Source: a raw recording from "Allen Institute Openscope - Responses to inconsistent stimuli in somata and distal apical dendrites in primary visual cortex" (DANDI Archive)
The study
Head-fixed mice on a running disc were habituated to repeating, consistent visual sequences. Inconsistent events were then introduced over several sessions during two-photon imaging of layer 2/3 or layer 5 pyramidal neurons in primary visual cortex, at cell bodies or distal apical dendrites.

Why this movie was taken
It is one of 50 sessions, not chosen for what it shows, and may be uneventful. Awake male mouse 433448 (Rbp4-Cre_KL100;Camk2a-tTA;Ai93, 112 days old), session 4 of 4; layer 5 distal apical dendrites, 20 µm deep. GCaMP6f brightens as calcium rises with activity. Left: fluorescence, fixed contrast. Right: dF/F above each pixel's clip median, black 0% to white +68%, dim pixels damped. Images A, B, C, D then grey, 0.3 s each, repeat every 1.5 s (first A at 1.4 s); an inconsistent image replaces D at 17.3 and 18.8 s. Running is near zero; pupil diameter varies, 0.35 to 0.63 mm. The 160 frames span 0 to 47.58 s, each averaging 9 raw frames (about 0.3 s), so faster changes blur. Pixels 1.04 µm; authors' motion correction, light smoothing, no bleaching correction; single plane.

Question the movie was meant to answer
Does dendritic calcium change during the sequences or around inconsistent images, and if so, where and when?

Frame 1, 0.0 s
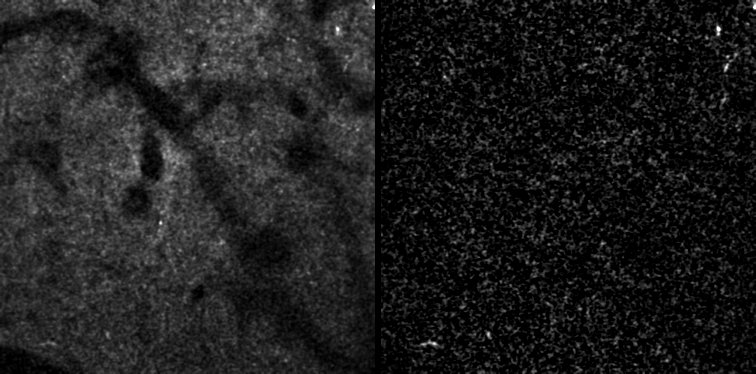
The tissue is the outer part of layer 1 in visual cortex, where layer 5 pyramidal neurons end their apical tufts as thin, spiny branches far from their cell bodies. The dark branching channels are most likely blood vessels, which lack GCaMP6f, and the dim, grainy tissue between them is a dense mesh of labelled dendrites, mostly too fine to resolve singly. In other work, tufts receive feedback from higher cortical areas and higher-order thalamus, while image-driven input reaches these cells largely on deeper dendrites. Calcium enters tuft branches through NMDA receptors and voltage-gated channels, during local dendritic spikes or when somatic spikes invade the tuft. The experiment asks whether breaking a learned A-B-C-D sequence changes this calcium.

Before the clip's first A onset, most of the tuft mesh is quiet, with dF/F showing only scattered noise. A few short segments stand out: small spots and a thin streak near the vessel on one edge, and a short process beside the vessel in the opposite corner. Their elongated shapes suggest calcium confined to individual branches, rather than a field-wide event. One frame cannot say whether this is spontaneous activity, or whether the quiet branches belong to silent neurons.

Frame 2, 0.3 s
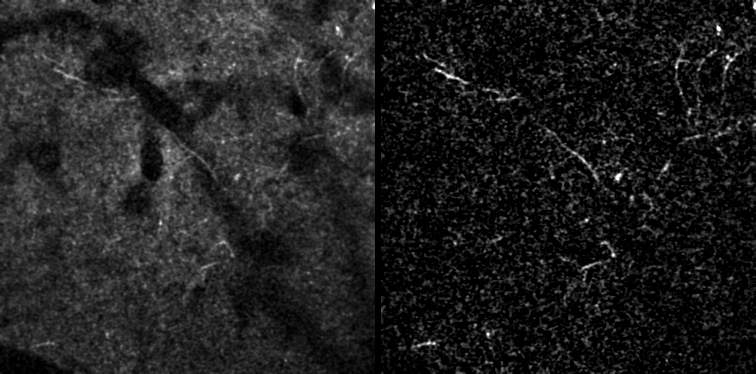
Several tuft branches take up calcium together, within one roughly 0.3 s frame. A thin process beside the large vessel, another running along that vessel's edge, a hooked branch deeper in the field and a group of curved branches in the far corner all brighten in both GCaMP6f fluorescence and dF/F. Most of the surrounding mesh stays at noise level, so a sparse subset of dendrites is active.

Calcium rises along tens of micrometres of each branch, which suggests regenerative spikes rather than input at single spines. Somatic bursts invading the tufts, or tuft-wide dendritic spikes, could recruit separated branches at once. Whether these belong to one neuron or several is unclear, since their connections lie outside this plane. A small focus shift could also reveal branches, although the vessel pattern stays largely in place.

If the sequence was already cycling, the previous A began near −0.1 s, so this cannot be called spontaneous.

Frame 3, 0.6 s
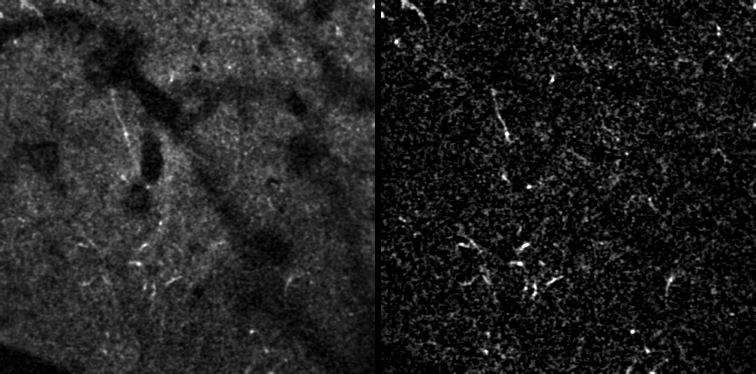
A different set of tuft branches now carries the calcium, while the branches active at 0.3 s are losing theirs. The process along the large vessel's edge and the one beside the vessel have fallen to about a quarter of their dF/F rise, while curved branches in the far corner keep about half. A straight process on the other side of that vessel has brightened, along with a branch at the near corner and a cluster of short segments deeper in the field. Those segments may be one tuft weaving through the thin imaging plane, though their connections are not visible.

The earlier branches' rapid fading suggests brief events, since GCaMP6f signals can fall substantially within a few hundred milliseconds. Their uneven decay also suggests more than one parent neuron. The turnover probably reflects different neurons or tuft compartments firing in succession, rather than calcium spreading from branch to branch. The vessels stay in place, so a large change of focus is unlikely. One such switch cannot be tied to an image.

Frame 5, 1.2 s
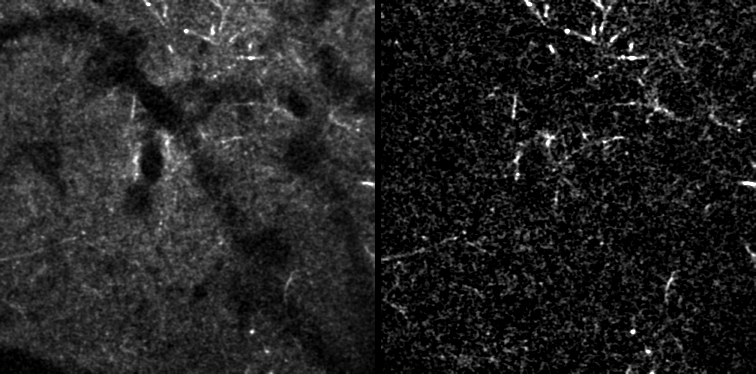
A new and larger set of tuft branches takes up calcium, abruptly, within the last 0.3 s or so. The branches active at 0.6 s stayed lit through 0.9 s, at about three quarters of their peak, and have now fallen to about a third. In dF/F, short bright segments cluster at one edge of the field, with forked processes beside the smaller vessel, branches around the oval vessel profile and a long thin process on the opposite side. Such synchrony across distant branches suggests spikes engaging much of one or more tufts, probably several neurons, though shared parentage is unproven.

One curved process and a few compact spots remain bright throughout, so calcium does not turn over everywhere at once. The vessels keep their outlines as closely as between any two neighbouring frames, so the swap of branches is better explained by neurons firing than by a change of depth.

This frame falls almost entirely before the 1.4 s A onset, probably during grey if the sequence was already cycling. The surge is therefore unlikely to be a response to that A, but it could trail the preceding image or be ongoing activity.

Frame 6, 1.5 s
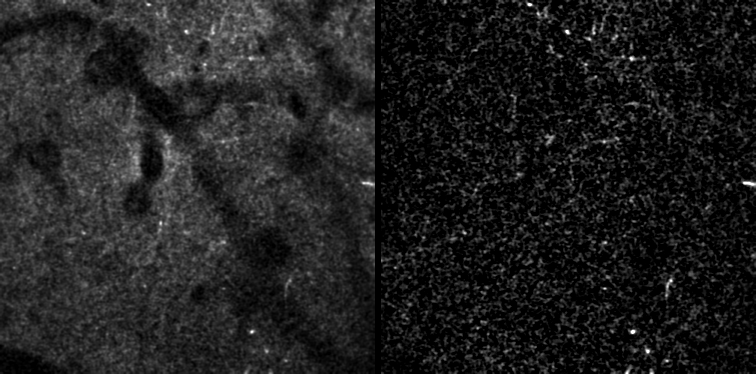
Calcium is falling through the tufts that lit at 1.2 s: as a group they have lost a little over half of their dF/F rise within about 0.3 s, leaving weaker traces of the segments at the field edge, the forked processes beside the smaller vessel and the branches around the oval vessel. Calcium extrusion and buffering after a brief burst can account for this, because GCaMP6f signals can halve in a few hundred milliseconds once spiking stops.

The vessels, including the oval profile and the lobe below it, keep their shape, so the branches have most likely fallen quiet rather than left focus. The 1.2 s surge and its decay therefore look like one short bout of spiking shared by many branches.

One short process at the field edge, the curved process and several compact spots stay bright. The curved process and the spots have held nearly constant since 0.6 s, so they probably belong to neurons that are still firing or recently fired again. No new set of branches lights up as the first A appears, although one presentation cannot rule out a response.

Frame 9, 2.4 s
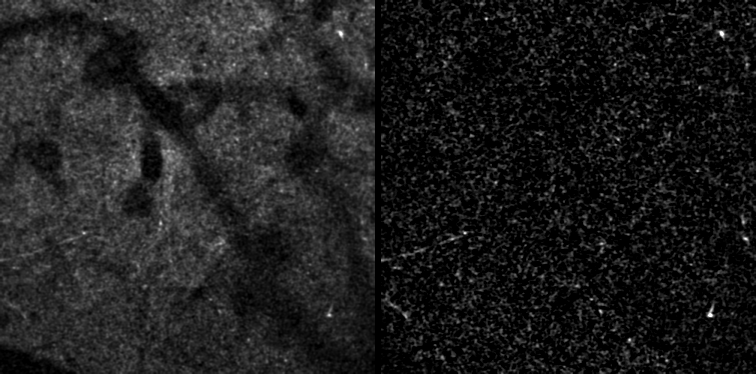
The bright branches of the tuft mesh fall into a near-complete lull during the first images of this sequence, then a few separate branches take up calcium around the time of D. By 1.8 s the short edge process had fallen to about 30% of its 1.5 s signal and the curved process and the compact spots to below half, and all were near noise by 2.1 s, so their long brightness ended as falling calcium. At 2.1 s little more than a hooked segment at the field edge is active.

Now a long, thin, beaded process of about 95 µm, which was also lit at 1.2 s, relights within one frame, with a shorter one nearby, and a stalked spot and a few puncta appear on the opposite side. Calcium along the whole length suggests a regenerative spike in that branch; sibling branches outside the plane may share it, since in single V1 layer 5 neurons tuft branches usually rise together (PMC6974354). The puncta may be branches crossing the plane. The oval vessel and its lobe hold their shape, so a large change of depth is unlikely. One coincidence with D does not show image tuning.

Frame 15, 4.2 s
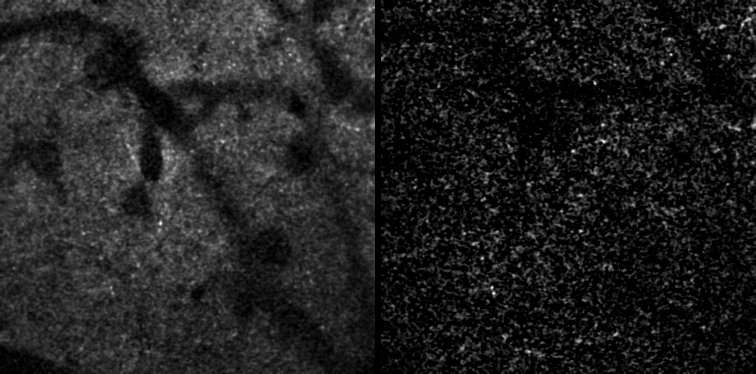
Small groups of tuft branches fire one after another through this sequence, and by the grey period most have fallen quiet. An edge segment and a thin process fade over the first second. A forked process and several short segments then flash together near B and almost vanish within one frame. Near D, calcium peaks in a corner process and its neighbouring spot, leaving only weak traces now.

The long beaded process and its shorter companion went dark after 2.4 s and relit together around 3.6 s, near C. Having been active in grey, then D, then C, they are not rigidly timed to one image, although image tuning remains possible because the sequence's mean orientation changes between repeats. Their pairing suggests one parent neuron or shared input.

Beneath these bouts, the whole unresolved mesh has brightened step by step from A to grey, by roughly 5%, in all parts of the field and while the vessels keep their outlines. This probably reports weak calcium summed over many dendrites too fine to resolve, building up through the images.

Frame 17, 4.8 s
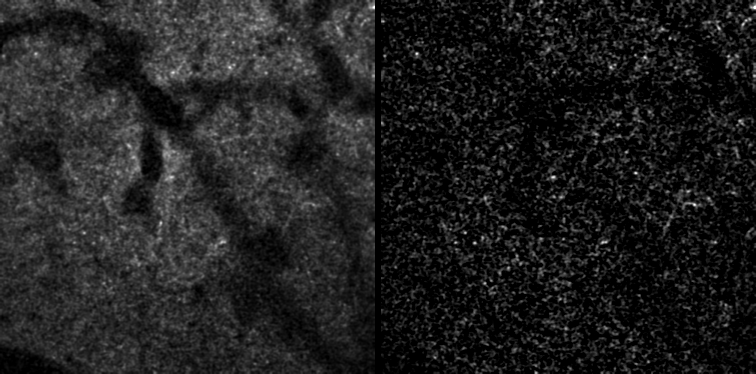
Calcium activity passes from one tuft branch to another as the next sequence starts. A sinuous process, several tens of micrometres long and on the oval-vessel side of the large vessel, relights around A, having flashed with the group near B at 3.3 s. By now, during B, it keeps only a short bright stretch, while a thin, bent or forked process across the large vessel has brightened and short segments near the far corner have appeared.

Calcium along much of the sinuous branch suggests a brief dendritic spike or an invading somatic burst. The later branch probably fired separately, since no calcium is seen travelling between them. The vessels hold their shape, so branches swapping in and out of focus is a weaker explanation.

The mesh-wide signal dips slightly as A begins and largely recovers by B, staying above its level at 3.0 s. It therefore looks like a sustained rise with a small dip, which may reflect many weakly active dendrites. One passage through A and B does not establish image tuning.

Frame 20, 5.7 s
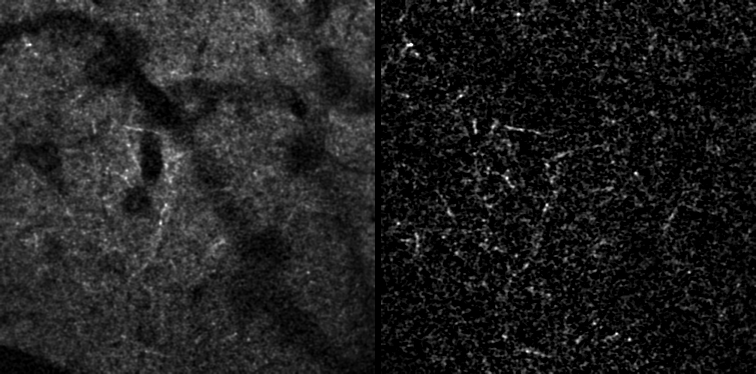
Calcium appears in two steps: a small group of tuft branches during C, then a broader, faint set after D, in the grey interval. A forked process and a few short segments brightened by 5.1 s and were still partly lit during D. Now a thin process crossing the end of the oval vessel, branches flanking that vessel, a long process leading away from it and separate segments near two field edges rise within one frame, while the fork is no longer clear. Synchrony across such distant branches suggests spiking in one or more tufts.

Like the 1.2 s surge, this event gathers around the oval vessel and falls in grey, but it is much weaker and its brightest members are different branches, so it is probably another set of neurons rather than the same tuft firing again. The grey interval at 4.2 s brought no such surge, so it does not recur every cycle. The vessels keep their outlines across the onset, and nothing suggests that a returning depth revealed these branches. They add to a mesh that is still bright as a whole.

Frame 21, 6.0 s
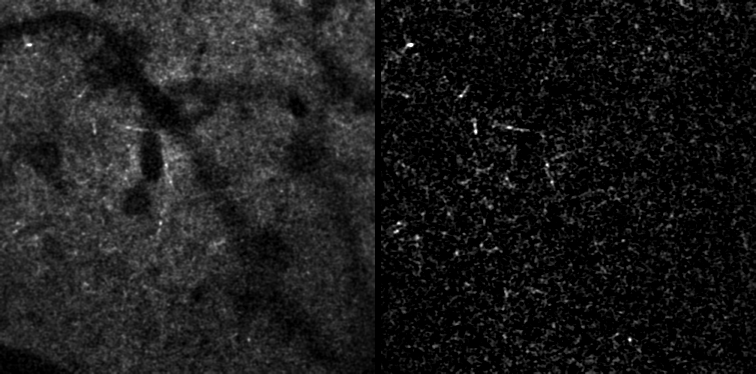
Calcium falls through the tuft mesh as A begins, but a few branches keep it. The unresolved mesh dims across the whole field by a few per cent within one frame, ending the raised level of the last two sequences, and the long process leading away from the oval vessel and the field-edge segments fade toward noise in dF/F. The process crossing the vessel's end and a short segment beside it stay lit. A short oblique process, a spot in the near corner and part of a branch flanking the vessel brighten slightly or become clearer.

The brightest branches of the 5.7 s event keep about three quarters of their signal, a slower loss than from 1.2 to 1.5 s. Decaying calcium after a brief burst is the simplest explanation, with the surviving branches perhaps having taken up more calcium or fired again. The vessels change less between these two frames than almost anywhere else, so a focus change is unlikely. No broad new recruitment accompanies A; the mesh-wide drop suggests that drive to many dendrites lapsed after the previous sequence ended.

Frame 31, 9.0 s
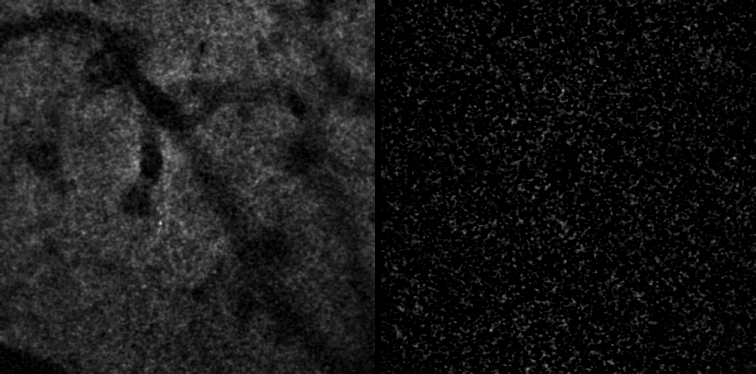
The tufts settle into a sparser state over about two sequences, in which only small groups of branches take up calcium and none matches the 1.2 s surge. A curved process across the large vessel lights faintly at 6.3 s, and the branches lit at 6.0 s are near noise by 6.6 s, during C. A short segment at the field edge, near the large vessel, brightens around D. In grey at 7.2 s, a curved process running from beside the oval vessel toward the large vessel and several short segments low on the oval-vessel side flash together, probably one spike shared by a tuft, and are dark at the next A. The long beaded process returns weakly near C at 8.1 s. One compact spot stays raised from about 6.9 to 8.4 s, then fades.

Now, as A begins, dF/F is almost uniformly noise, and the whole mesh is at its dimmest so far. The pupil has narrowed from its early peak, so lower arousal may be letting fewer tufts fire, though that is a guess; the changing mean orientation of the images could also matter. The vessels hold their shape, favouring real silence.

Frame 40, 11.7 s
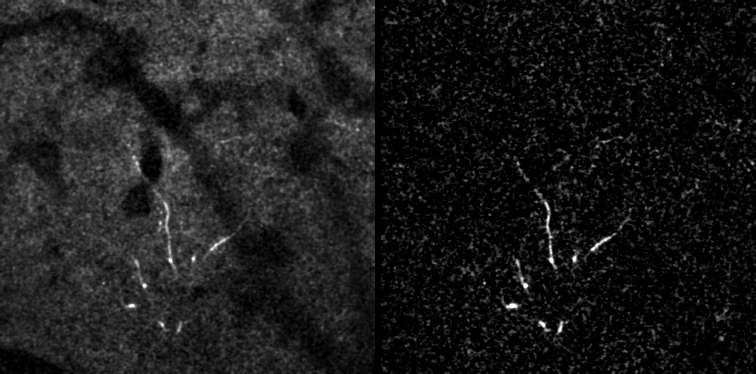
The lull ends with three separate tuft groups taking up calcium. Thin processes and compact spots in the far corner beyond the smaller vessel light during B at 9.3 s and peak together around C; by D only a spot or two remain, while the main vessels barely change, so a brief spike fits. In C at 11.1 s the long beaded process relights briefly, as it did near C at 3.6 and 8.1 s.

The third group, around and below the oval vessel, lights weakly in grey at 10.2 s and is gone by 10.5 s. It stays near noise at 11.4 s, during D, then relights far more strongly now, again in grey: a long process, an oblique branch and several short segments. The same members returning together suggests one tuft or shared input, and the stronger repeat suggests a larger burst.

The two appearances are one full sequence apart, so a delayed response to D or its offset is possible, though several earlier cycles lacked one. The surges at 1.2 and 5.7 s also fell in grey, but in other branches. The vessels stay in place, so the rise is calcium rather than a change of depth.

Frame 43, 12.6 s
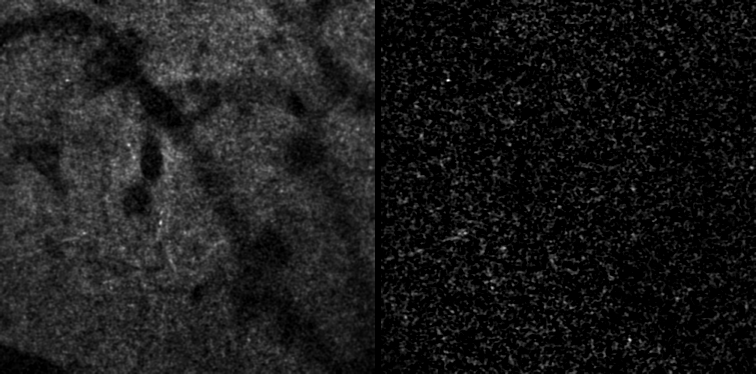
The tuft group around and below the oval vessel completes a single shared calcium transient. The long process, the oblique branch and the short segments brighten further together at 12.0 s, as A begins, fade to about a third through B and reach near noise by C. Their common rise and fall strengthens the case for one tuft driven by a somatic burst or tuft-wide dendritic spike, although closely shared input remains possible; in single V1 layer 5 neurons, tuft branches usually rise together (PMC6974354). Because calcium was already up in the preceding grey, A did not start this event, and whether A prolonged it is unclear.

The fall takes about 0.6 s, plausible for GCaMP6f once spiking stops. The brightest spots fade last, perhaps simply because they started brightest. Faint traces of the long and oblique processes persist in raw fluorescence, and the oval vessel stays in place, so falling calcium explains the loss better than lost focus. Part of the long beaded process, off to one side beyond the oval vessel, is faintly active in C, as it was one sequence earlier at 11.1 s.

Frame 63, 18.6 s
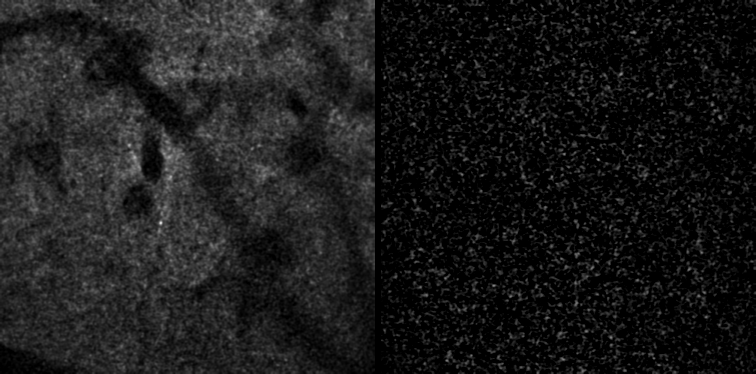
Soon after the oval-vessel transient, one of the broader events so far fills another set of tufts: in D at 12.9 s, short segments between the large curved vessel and the oval vessel light together, with one across the large vessel. They peak in grey at 13.2 s, fade to about two thirds as A begins at 13.5 s and are gone by B, as expected of a burst shared across one or a few tufts. The far-corner spots last lit at 9.6 s return around B and C, and the long beaded process relights in grey at 14.7 s, before more than a second of near-silence from 15.3 s.

Some edge branches stir weakly at 16.8 s, and the beaded process and its companion relight in C at 17.1 s, before anything inconsistent appears. During the inconsistent image, two thin processes on the oval-vessel side light faintly. In grey at 17.7 s compact spots and thin processes beyond the large vessel flash, joined at 18.0 s, in A, by short segments further along that side. By 18.3 s all are dark.

These branches are few compared with those at 13.2 s, and the mesh-wide rise is within the range of earlier cycles, so a surprise response is possible but ordinary turnover is enough.

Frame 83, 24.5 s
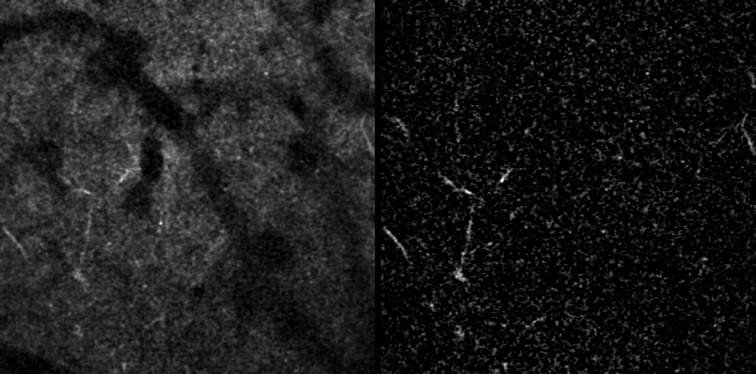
The tufts stay mostly silent for about two and a half sequences after the second inconsistent image begins at 18.8 s, then two sets of branches on opposite sides of the large vessel take up calcium in turn. No branch lights during that image, in the grey after it or in the next A, and the mesh as a whole rises no more than in earlier cycles, so it evokes no visible tuft event here. A short process at the far field edge with faint thin ones in the corner beyond the smaller vessel lights at 19.8 s, in B, then only weak spots and a faint thin process at 20.6 s, and a few spots and segments in that far corner at 21.2 s.

Calcium begins to rise at 23.3 s, in D, and by 23.6 s, in grey, short segments, a forked spot and thin processes beyond the large vessel are lit together. The vessels hold their outlines, so a spike or burst shared across these branches fits best. It is over by 23.9 s.

Now, near C, branches beside the oval vessel, a long process ending in a bright spot and segments at both field edges are lit, probably from other neurons, again with the vessels unchanged. Both sets follow a consistent sequence, so neither needs a surprise signal.

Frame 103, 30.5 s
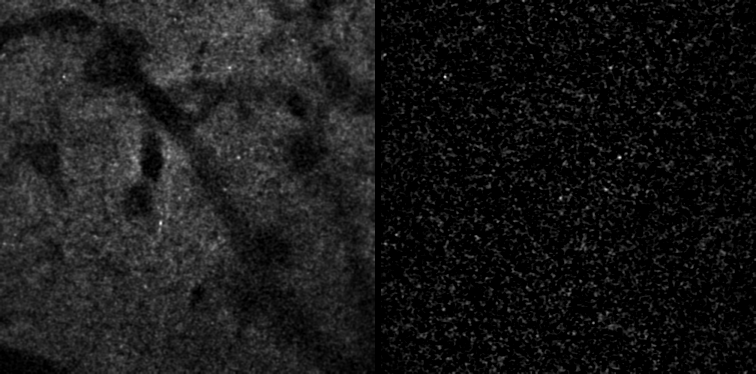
Several brief bouts of calcium break up a mostly quiet tuft mesh. In D at 24.8 s, short segments below the oval vessel, near the field edge, flash as the earlier branches fade, and all are near noise by 25.4 s, around A onset.

At 26.9 s, as A begins, a strong group lights in the far corner around the smaller vessel: a forked process, several thin branches and a bright kinked segment. Their common rise within one frame and their fall to about half at 27.2 s and a tenth by 27.5 s suggest a burst in one tuft. Near C at 27.5 s, only a short process across the large vessel and weak spots remain active.

In grey at 28.1 s, intense short segments light at the field edge beyond the large vessel; they persist through A, when fainter segments appear around the oval vessel, and fade during B. A thin process of nearly 100 µm appears in D at 29.3 s and persists in grey, when the short process and a spot from 27.5 s also return weakly, perhaps sharing a parent or input.

Now, near C, only isolated puncta exceed noise. The vessels keep their shape throughout, so these comings and goings are best read as calcium.

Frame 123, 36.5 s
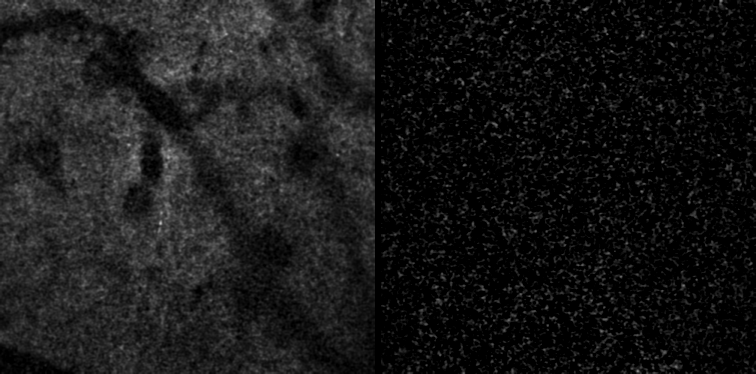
Individual tuft branches stay near silent for about three sequences, then a small group takes up calcium and loses it again. From 30.8 to 35.3 s, dF/F holds at noise apart from weak puncta, clearest at 32.0 to 32.3 s, during C and D. A beaded process below the oval vessel stays visible in raw fluorescence but dark in dF/F, so it is in focus with little calcium change, which suggests real quiet there.

The mesh as a whole is not silent, however. It still brightens slightly from A and B toward D and grey in each of these sequences, by a few per cent at most. The images, or activity timed by them, therefore still appear to reach many dendrites weakly, without spikes strong enough to fill single branches.

At 35.6 s, in grey, short segments and compact spots beyond the large vessel light with one spot beside the oval vessel, probably a brief spike or burst. Most of this calcium is gone by 35.9 s. Other grey periods in this stretch brought no bright branch, so grey does not reliably recruit the tufts. The vessel outlines do not change, so neither the silence nor the loss needs a depth shift.

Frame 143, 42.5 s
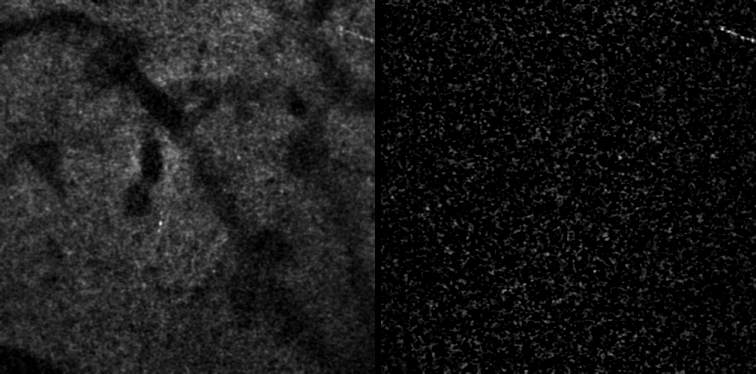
Four bouts of calcium interrupt the quiet. The group of spots and short processes last lit at 35.6 s returns partly in D and grey, at 36.8 to 37.1 s. At 37.4 s, as A begins, a curved process and a forked one across the large vessel brighten together with two compact spots on the oval-vessel side. They keep about three quarters of their signal in B and are dark by C, as expected of a spike or burst shared within a tuft or among a few neurons. Two sequences of near silence follow.

At 41.0 s, near C, the curved process, spots and thin branch in the far corner beyond the smaller vessel light strongly together. They are the same branches that fired at 9.6 and 14.1 s, also near C, which suggests one tuft that sometimes responds in that part of the sequence. At 41.9 s, as A begins, a wider set lights along the field edge beyond the large vessel, with a long thin process and segments near the curved vessel; a third remains 0.3 s later.

Now, near C, a beaded process of about 40 µm lights at the far field edge, probably a thin tuft branch, though a labelled axon could look similar. The vessels hold still throughout.

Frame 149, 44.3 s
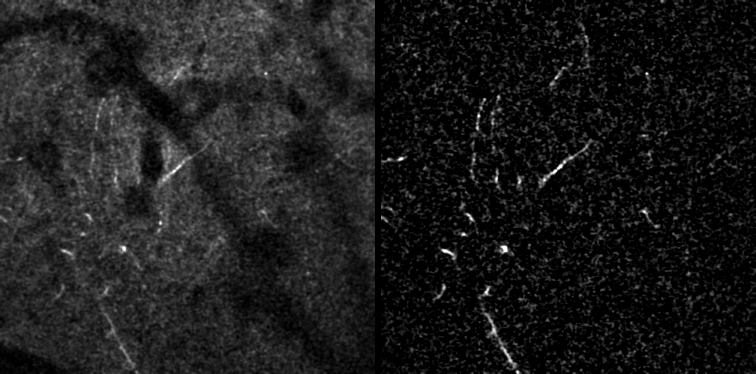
Calcium rises together across one of the broader tuft groups in the clip, after almost a second of near silence. The beaded process at the far edge is faint by 42.8 s, and the mesh shows no bright branches through D's end, grey, A and about B. Around C at 44.0 s, an oblique branch beside the oval vessel, a long process below it, a compact spot and short segments light together, with two thin parallel processes beside the vessel already faintly visible. Now, near D onset, the same branches are brighter, joined by weaker segments across the large vessel and short ones at the field edge.

This two-step build-up suggests sustained bursting or dendritic spikes shared across one tuft, perhaps with other neurons joining. The vessels show no more than the usual frame-to-frame change, so the rise is calcium and not a change of depth.

The layout recalls the 11.7 s group, but its branches run elsewhere and those of 11.7 s stay dark, so this is a different tuft or set of tufts. This one rises during C and D, the other rose in grey, and this surge needs no inconsistent image.

